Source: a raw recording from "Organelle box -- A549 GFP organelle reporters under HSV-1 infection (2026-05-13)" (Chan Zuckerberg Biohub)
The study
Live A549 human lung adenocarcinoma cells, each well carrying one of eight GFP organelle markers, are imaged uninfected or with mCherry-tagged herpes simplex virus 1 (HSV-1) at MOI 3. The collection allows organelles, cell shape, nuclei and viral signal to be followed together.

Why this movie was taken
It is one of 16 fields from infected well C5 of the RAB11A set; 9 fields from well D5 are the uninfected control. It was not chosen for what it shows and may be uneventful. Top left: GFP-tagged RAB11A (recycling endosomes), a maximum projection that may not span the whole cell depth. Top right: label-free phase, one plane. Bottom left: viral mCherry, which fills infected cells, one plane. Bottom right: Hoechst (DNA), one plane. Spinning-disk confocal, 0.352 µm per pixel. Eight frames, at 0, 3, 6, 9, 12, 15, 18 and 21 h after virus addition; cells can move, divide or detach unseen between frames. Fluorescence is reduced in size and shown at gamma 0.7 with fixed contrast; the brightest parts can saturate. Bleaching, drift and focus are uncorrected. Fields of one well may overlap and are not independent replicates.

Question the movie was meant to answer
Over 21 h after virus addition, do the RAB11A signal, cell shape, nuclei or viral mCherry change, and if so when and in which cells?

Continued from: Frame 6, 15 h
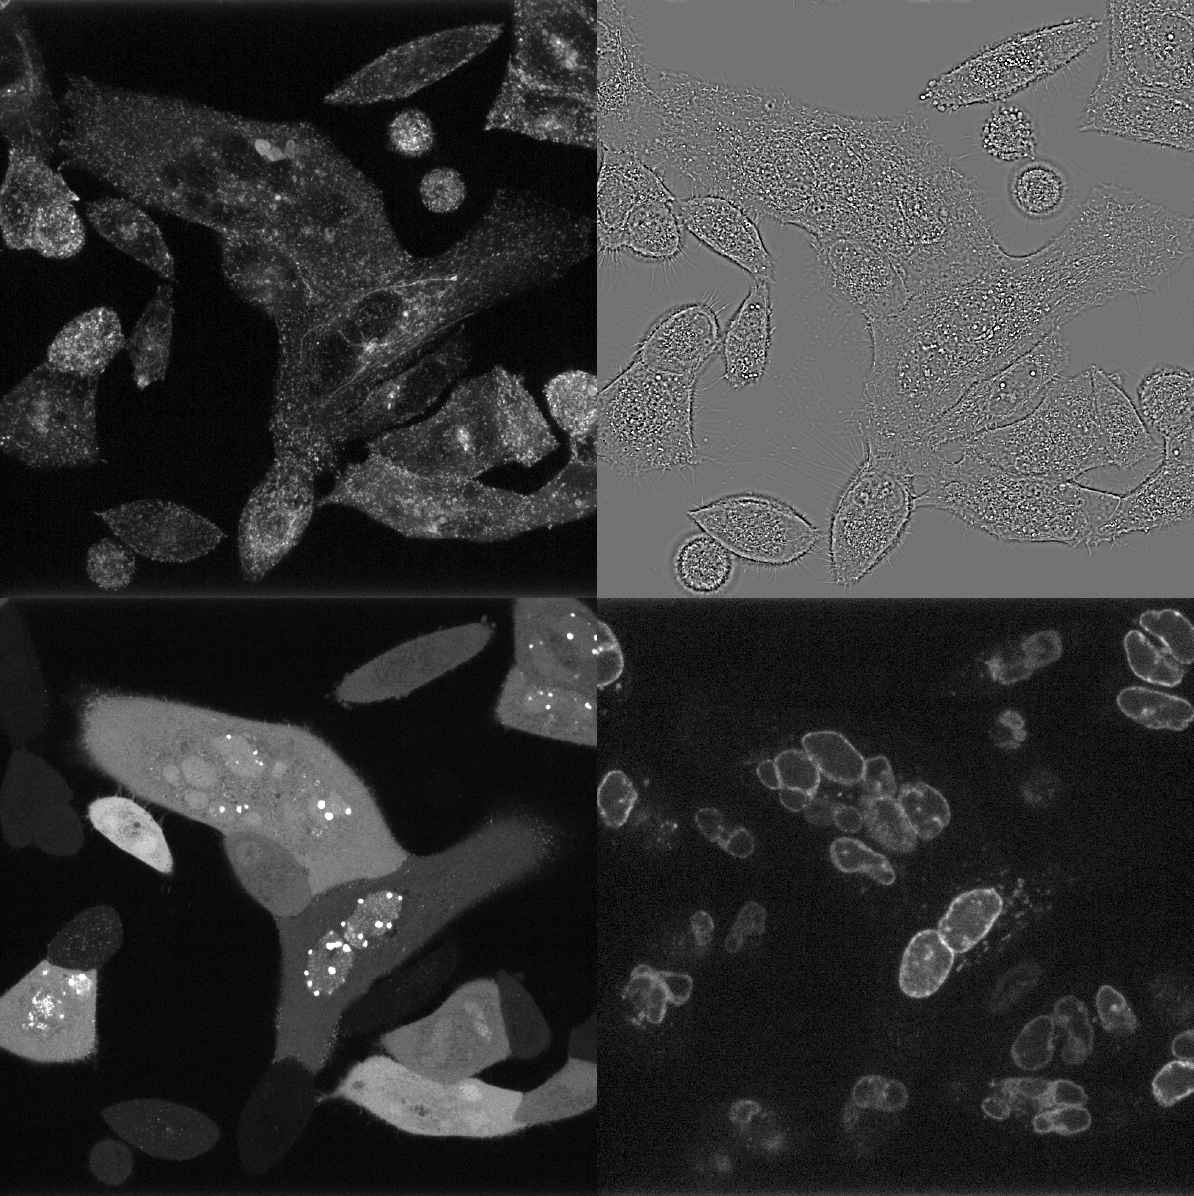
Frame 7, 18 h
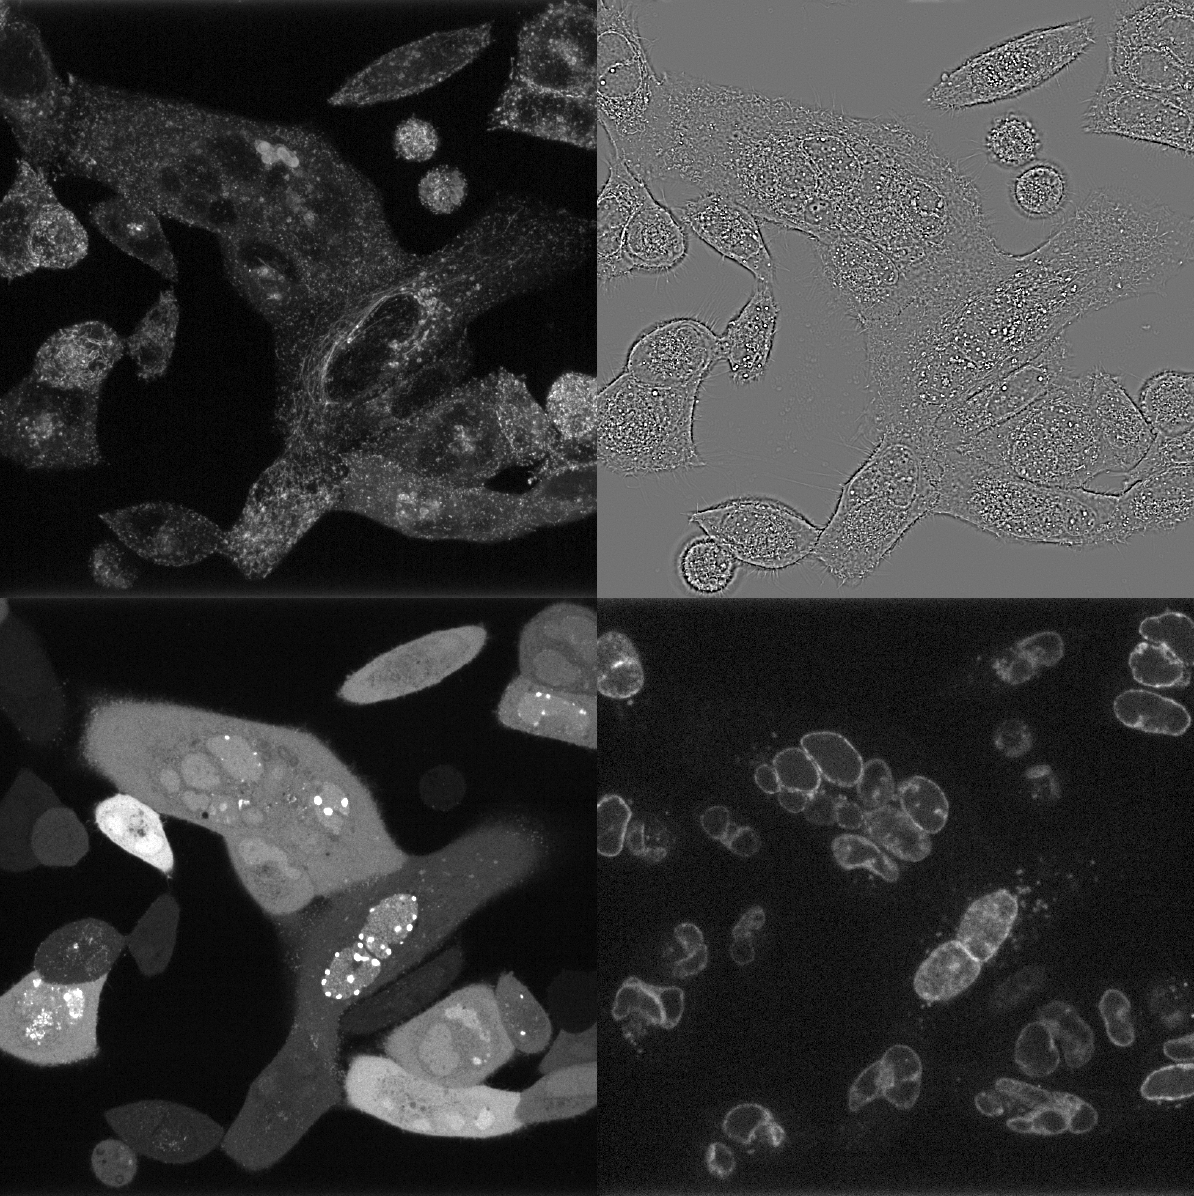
Infected cells are converging in viral expression without mixing. The spindle-shaped cell at the foot of the binucleate cell has brightened about fourfold and now nearly matches it, while the binucleate cell is almost unchanged; RAB11A stays much denser on the spindle's side. The syncytium's neighbour has likewise risen to the syncytium's level, with part of their border still visible. Catch-up expression on each side of an intact membrane explains this better than fusion, although matched mCherry alone cannot exclude it.

Viral expression is still starting in stragglers: one of the two rounded cells near the upper spindle, another rounded cell at the right edge and a small spindle at the left turn faintly positive, while the other rounded cell stays dark. The lower-right multinucleate body now has nuclei brighter than its cytoplasm, as the syncytium did earlier.

In the binucleate cell, RAB11A now forms long curved strands around the nuclei, probably endosomes stretched or aligned along microtubules. Its mCherry foci persist, but Hoechst fills the nuclear interiors and the rims no longer stand out. Syncytial and upper-right nuclei in the same plane keep rims two to three times brighter than their centres, so a focus shift of the whole field does not explain it. The nuclei may have moved in depth, or DNA, possibly viral, may have accumulated inside.

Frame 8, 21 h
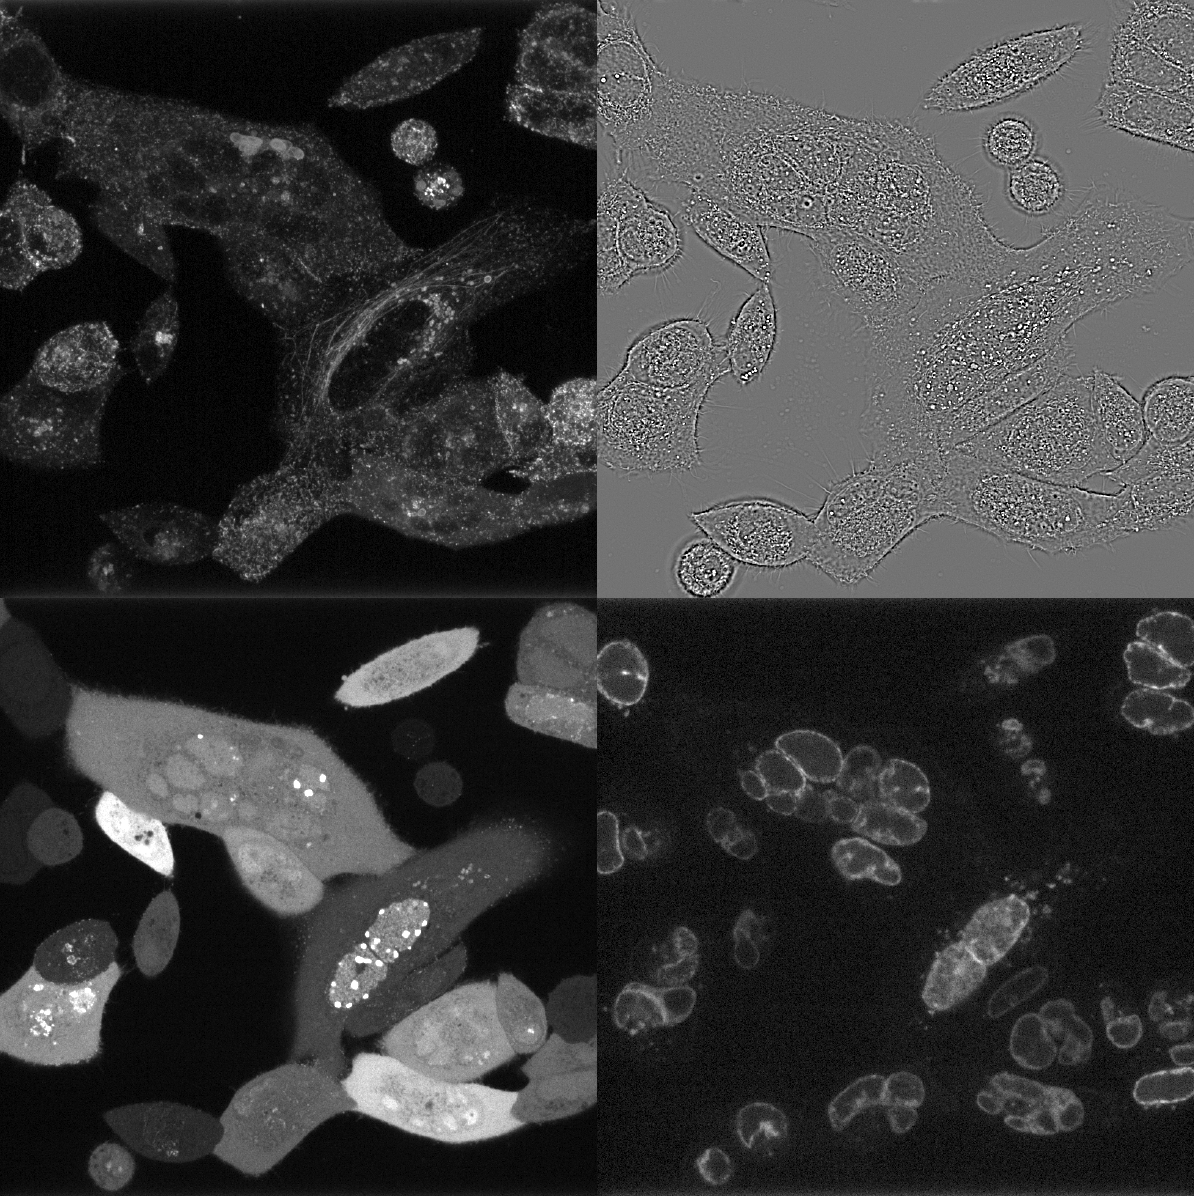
Viral expression is still rising, and infected cells in contact remain separate. The spindle at the binucleate cell's foot is now clearly brighter than it, and the syncytium's neighbour outshines the syncytium, each across a sharp border, so infected cells can touch for hours without mixing cytoplasm.

The last dark rounded cell near the upper spindle now carries faint mCherry. Both rounded cells there have clumped, fragmented-looking DNA, and RAB11A in the brighter one has collapsed into coarse clumps. They may be dying, though both still accumulate reporter. RAB11A also gathers into a single bright clump in the small spindle at the left, so coarse clustering of recycling endosomes is not confined to rounded cells.

The binucleate cell keeps its bright nuclear foci and accumulates mCherry granules, some ring-like, beside its nuclei, among Hoechst specks and phase-bright granules. Such specks were visible there at 3 h and also surround nuclei in uninfected cells, so they are probably dye-laden degradative compartments; the mCherry granules are new and have no counterpart in uninfected cells, so they may be viral assembly sites or reporter taken up for degradation. Its RAB11A strands now run as longer parallel bundles.

RAB11A puncta fade further in the syncytium, and its smooth bright bodies spread into two groups, perhaps swollen endosomes. The uninfected cells dim far less over the infected cell's later hours, so bleaching is at most a small part; flattening or focus may contribute.

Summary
HSV-1 enters cells, expresses genes from their nuclei and redirects membrane traffic; RAB11A marks recycling endosomes. The sheet began spread, with a few blebbed cells and no viral mCherry. Contraction became widespread by 6 h, when faint reporter first appeared, and cells covered about 77% of the field at 0 h but 57% at 6 h and half by 12 h. Two uninfected fields instead spread, from just over 70% to above 80% by 12 h. By 9 h expression had risen sharply and several cells had probably fused into one many-nucleated syncytium; further probable fusions followed by 12 and 15 h. Borders of unequal mCherry showed that other touching cells stayed separate.

Infection was asynchronous: most cells were positive by 15 h, and the last dark rounded cell turned faintly positive by 21 h. Cells without detectable reporter still divided by 3 h and between 6 and 9 h. Nuclei in many positive cells became pale with Hoechst-rich rims, and some gained bright mCherry foci, consistent with viral replication or assembly compartments displacing chromatin. Contraction was reversible in places: the large binucleate cell respread by 9 h, and the fibre-trailing spindle broadened by 21 h. RAB11A sites diverged, fading in the syncytium and becoming strand-like in the binucleate cell. Two rounded cells may have been dying.

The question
The movie, read beside uninfected fields, answers this largely. Viral mCherry clearly changes: absent at 0 and 3 h, faint in a few cells at 6 h, strong in some by 9–12 h and nearly universal by 21 h. Shape changes mainly between 3 and 6 h, often before detectable reporter; two other infected fields contract by 6–9 h and the two uninfected ones do not. Nuclear rims appear in the binucleate cell at 6 h and are widespread by 12–15 h, stronger than in uninfected nuclei; the binucleate cell loses its strong rims by 18 h while other nuclei keep theirs. RAB11A crowds in contracted cells at 6 h, regathers in the syncytium at 12 h, then disperses, while streaks in the binucleate cell at 12 h grow into strands by 21 h. Syncytial RAB11A halves from 9 to 21 h while uninfected cells lose under a tenth, so bleaching explains little. The comparison is between two wells, 3 h gaps hide events, and flattening and focus still affect RAB11A.

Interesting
1. The binucleate cell concentrates mCherry in nuclear foci while its cytoplasm stays dim, whereas the bright syncytium has few foci for its size. Brightness does not settle it: the bright angular cell also has many. The reporter may join viral assemblies, or aggregate. I am sure of the difference, not its cause. Test by identifying the tagged product, staining ICP8 and capsids, and blocking viral DNA synthesis.

2. Fusion seems selective: a syncytium forms by 9 h, takes in another cell by 12 h, and other pairs seem to fuse by 15 h, yet some infected neighbours keep sharp mCherry borders through 21 h. Receptor level, junctions or timing of glycoprotein expression could decide. Selectivity is moderately certain, since the fusions themselves went unseen. Test with minute-scale imaging, mixed two-colour cells, membrane labels and gB or gD blockade.

3. RAB11A becomes long perinuclear bundles in the binucleate cell while fading to scatter and smooth bodies in the syncytium. Similar smooth bodies appear in a large multinucleate body in another infected field, but comparable bundles were not evident in the two other infected fields or in uninfected binucleate cells examined, so the bundles rest on one cell. Recycling could be rerouted along microtubules, or membranes folded; in other work, impaired endosome fission makes recycling endosomes tubulate in HSV-1-infected cells (PMC8262985). Test with tubulin labelling, nocodazole, transferrin recycling and electron microscopy.

